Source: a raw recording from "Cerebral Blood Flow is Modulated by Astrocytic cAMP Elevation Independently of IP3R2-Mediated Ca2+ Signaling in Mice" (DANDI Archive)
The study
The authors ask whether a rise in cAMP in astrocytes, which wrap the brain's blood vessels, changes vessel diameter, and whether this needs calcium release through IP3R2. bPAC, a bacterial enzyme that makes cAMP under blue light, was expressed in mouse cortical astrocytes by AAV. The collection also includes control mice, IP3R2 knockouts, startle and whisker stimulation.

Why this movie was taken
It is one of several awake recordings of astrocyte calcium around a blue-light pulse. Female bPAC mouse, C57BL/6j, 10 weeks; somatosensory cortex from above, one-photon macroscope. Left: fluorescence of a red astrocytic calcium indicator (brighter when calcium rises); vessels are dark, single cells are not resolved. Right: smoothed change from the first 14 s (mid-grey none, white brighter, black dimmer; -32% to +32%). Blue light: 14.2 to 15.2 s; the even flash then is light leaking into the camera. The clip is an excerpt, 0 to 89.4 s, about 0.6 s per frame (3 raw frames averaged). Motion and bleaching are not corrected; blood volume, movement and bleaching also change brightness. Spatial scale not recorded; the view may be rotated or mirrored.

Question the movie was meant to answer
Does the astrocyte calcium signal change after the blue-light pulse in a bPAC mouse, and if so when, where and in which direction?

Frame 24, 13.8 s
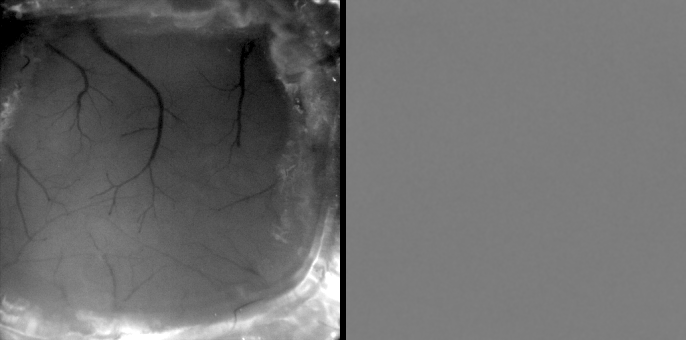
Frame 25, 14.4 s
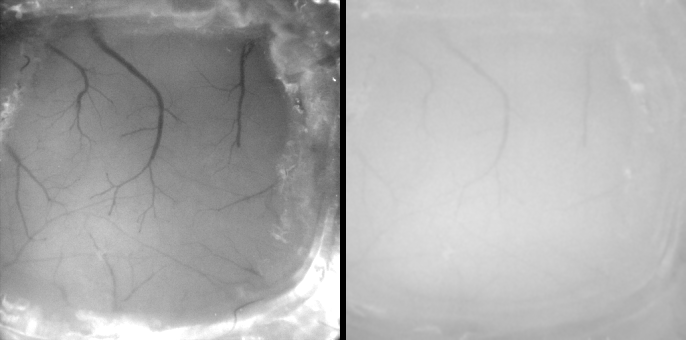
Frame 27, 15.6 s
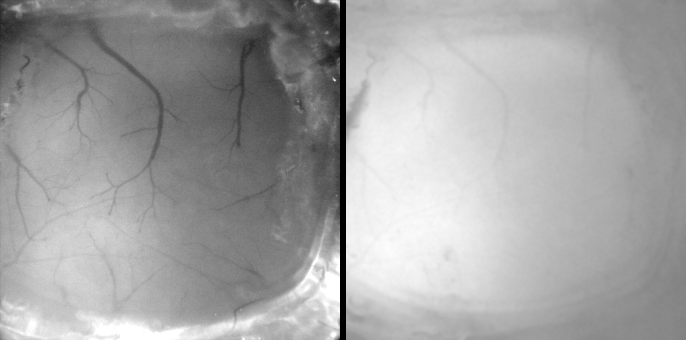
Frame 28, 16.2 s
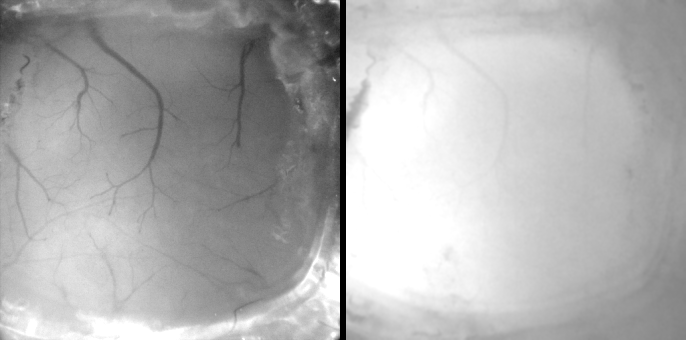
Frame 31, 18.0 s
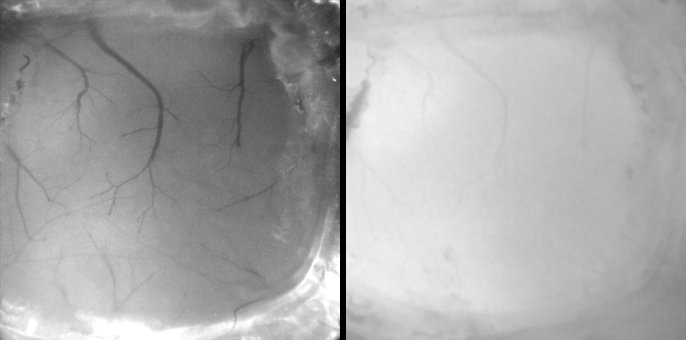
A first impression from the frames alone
Astrocyte calcium rises within the light pulse and peaks only 1 to 1.6 s after it. Frames: with leak allowed for, signal is already up about 3 to 12% at 15.0 s, less than 0.8 s after light onset. It keeps rising after the light is off and plateaus at 16.2 to 16.8 s at about 33% in the strongest territory. Established: bPAC makes cAMP and does not release calcium directly, so at least one further step must fit into this delay. Inference: either the step from cAMP to calcium in cortical astrocytes takes under a second, or light-evoked arousal acts in parallel. The notes say a control mouse given the same pulse showed no rise, which favours cAMP, but that is one animal. Onset within the pulse is hidden by leak.

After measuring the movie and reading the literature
Astrocyte calcium rises within a second of light
In five of five recordings from two mice whose astrocytes carry a light-driven cAMP enzyme, astrocyte calcium signal rose within about a second of a blue flash beginning and peaked one to two seconds after it ended, while one control mouse showed no such rise; whether the rise starts before the light goes off is likely but not directly seen.

What could not be tested comes first. No knockout, receptor block, cAMP trace or unaveraged frame is available here, and there is one control mouse. The cause is therefore inferred.

What is seen: astrocytes carrying a light-driven cAMP enzyme brighten quickly after a blue flash in five of five recordings, from two mice by vessel matching. The one control recording shows no rise after the pulse, although its indicator reports spontaneous events. In the main movie the strongest areas reach 29% in the first leak-free frame and 34% at 16.2-16.8 s. Nearly half of the pixels peak slightly later, at 17.4 s.

'Within the pulse' is weaker. Each frame averages three exposures, and the last one in frame 26 falls after light-off, so averaging could move a post-pulse rise into that frame. After subtracting leak with the share measured in the control, frame 26 holds about 11-12% in the strongest areas, against at most 3.5% for the same statistic in unstimulated stretches of the main movie (up to 8.1% later in one other movie, whose own frame-26 value is 29%). But the last exposure alone could account for this in 64% of main-movie pixels. Only the strongest areas need an earlier start, and this holds in all five bPAC movies. Fits place onset at about 0.7 s for a saturating rise and about 0.4-0.6 s for a ramp, with one movie unconstrained. Averaging cannot produce the rise itself, which is large in frames free of leak.

Rivals: photoactivation of some red indicators by blue light is known, but brightness here grows after light-off, and two recordings with equal flash images respond differently. Arousal by the visible flash remains the main rival. The male mouse's image moves at the pulse, and the early map resembles spontaneous events in some movies (r up to 0.90) and not in others (down to -0.35). Nor does the early map follow the flash pattern consistently. Against arousal are the silent control, the nearly still female mouse, and slopes well above those of spontaneous events.

The nearest opened paper shows a light-driven Gs receptor raising calcium in cultured astrocytes, mostly through ATP. Optogenetic Gq activation in vivo was reported with onset of 2.8 s or more under other criteria. What may be new is the short delay after cAMP production in awake cortex. The source paper could not be opened; its title suggests that the calcium response is treated there. The delay sums cAMP build-up, release and indicator response, so it limits but does not measure the cAMP-to-calcium step.

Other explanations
1. Arousal or startle to the visible flash: sole cause about 17%, contributor about 35%. For: awake mice; in the main movie the later-filling upper-left is where spontaneous events are strongest; the male mouse's image shifts 0.6-0.7 px in the pulse; only one control. Against: that control saw a flash without rise or movement; the female mouse shifts 0.1 px or less in the frames after the pulse in three recordings yet responds (0.24 px only later in one); rises are steeper than spontaneous events. Steepness alone does not exclude a synchronised arousal response.
2. Blue-light photoactivation of the red indicator: sole cause about 5%, small contribution possible. For: R-GECO1 brightens after blue light with decay near 1 s, RCaMP does not (PMC3586699); the indicator is unnamed, and expression in the control may differ. Against: brightness still grows after light-off; control shows none; two recordings of one mouse have equal flash images (slope 1.016) and baselines within 8%, yet responses differ about 1.3-1.5x.
3. Leak subtraction: under 3% for the rise itself, since frames 27-29 carry no leak; about 25% that no calcium rise precedes light-off in the main movie, given the last exposure of frame 26.
4. Blood volume, motion, light-induced dilation: under 5%; brightening is 20-70% in about a second over tissue, with little motion in the female mouse.

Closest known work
NEAREST: PMC4169180 (opened). A light-driven Gs receptor raises calcium in cultured astrocytes; adenylate cyclase and PLC inhibitors block it, and most of it depends on ATP/P2Y1. Same: cAMP-side optogenetics to astrocyte calcium. Left as new: bPAC rather than a receptor, awake cortex, onset under a second.
PMC8019746 (opened): in vivo Opto-alpha1AR (Gq), 1 s blue light, onset 2.76 s (strong) or 5.71 s (weak), rise 4.92 s. Differs in indicator, single-cell 120% threshold and at least partly anaesthesia, so the speed comparison is only indicative.
PMC6981284 (opened): noradrenaline gives astrocyte calcium by alpha-1 and slower cAMP by beta receptors; propranolol leaves calcium intact. This speaks against beta-receptor cAMP being needed for that calcium; no bPAC.
PMC10487464 (opened): awake control mice dilate arterioles to a cortical LED, attributed to seeing it.
PMC3586699 (opened): R-GECO1 photoactivation artefact.
PMC12554215 (opened at keywords): photoactivated cyclase in cortical astrocytes; passages returned held no calcium measurement.
PMC12260423 (source): tried, not available.

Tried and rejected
Leak as the whole cause: rejected (leak-free frames 27-29; control leak vanishes). Calcium in frame 25: no evidence in most fits, and the flash image is unchanged between two recordings with different responses, though ramp fits allow an onset as early as light-on in rec_16130048 and rec_16130045. A single latency of 0.7 s: my first fit; a ramp shape gives 0.4-0.6 s, so I widened it. Pure photoactivation: rejected as sole cause. Motion in the main movie: 0.1 px or less. rec_16130128 as a leak-free clock: rejected, it has an even frame-25 step of about 750 raw units in dim areas. Map matching as proof of local drive: inconsistent between movies. The last-exposure test in the control is meaningless because its response is near zero.

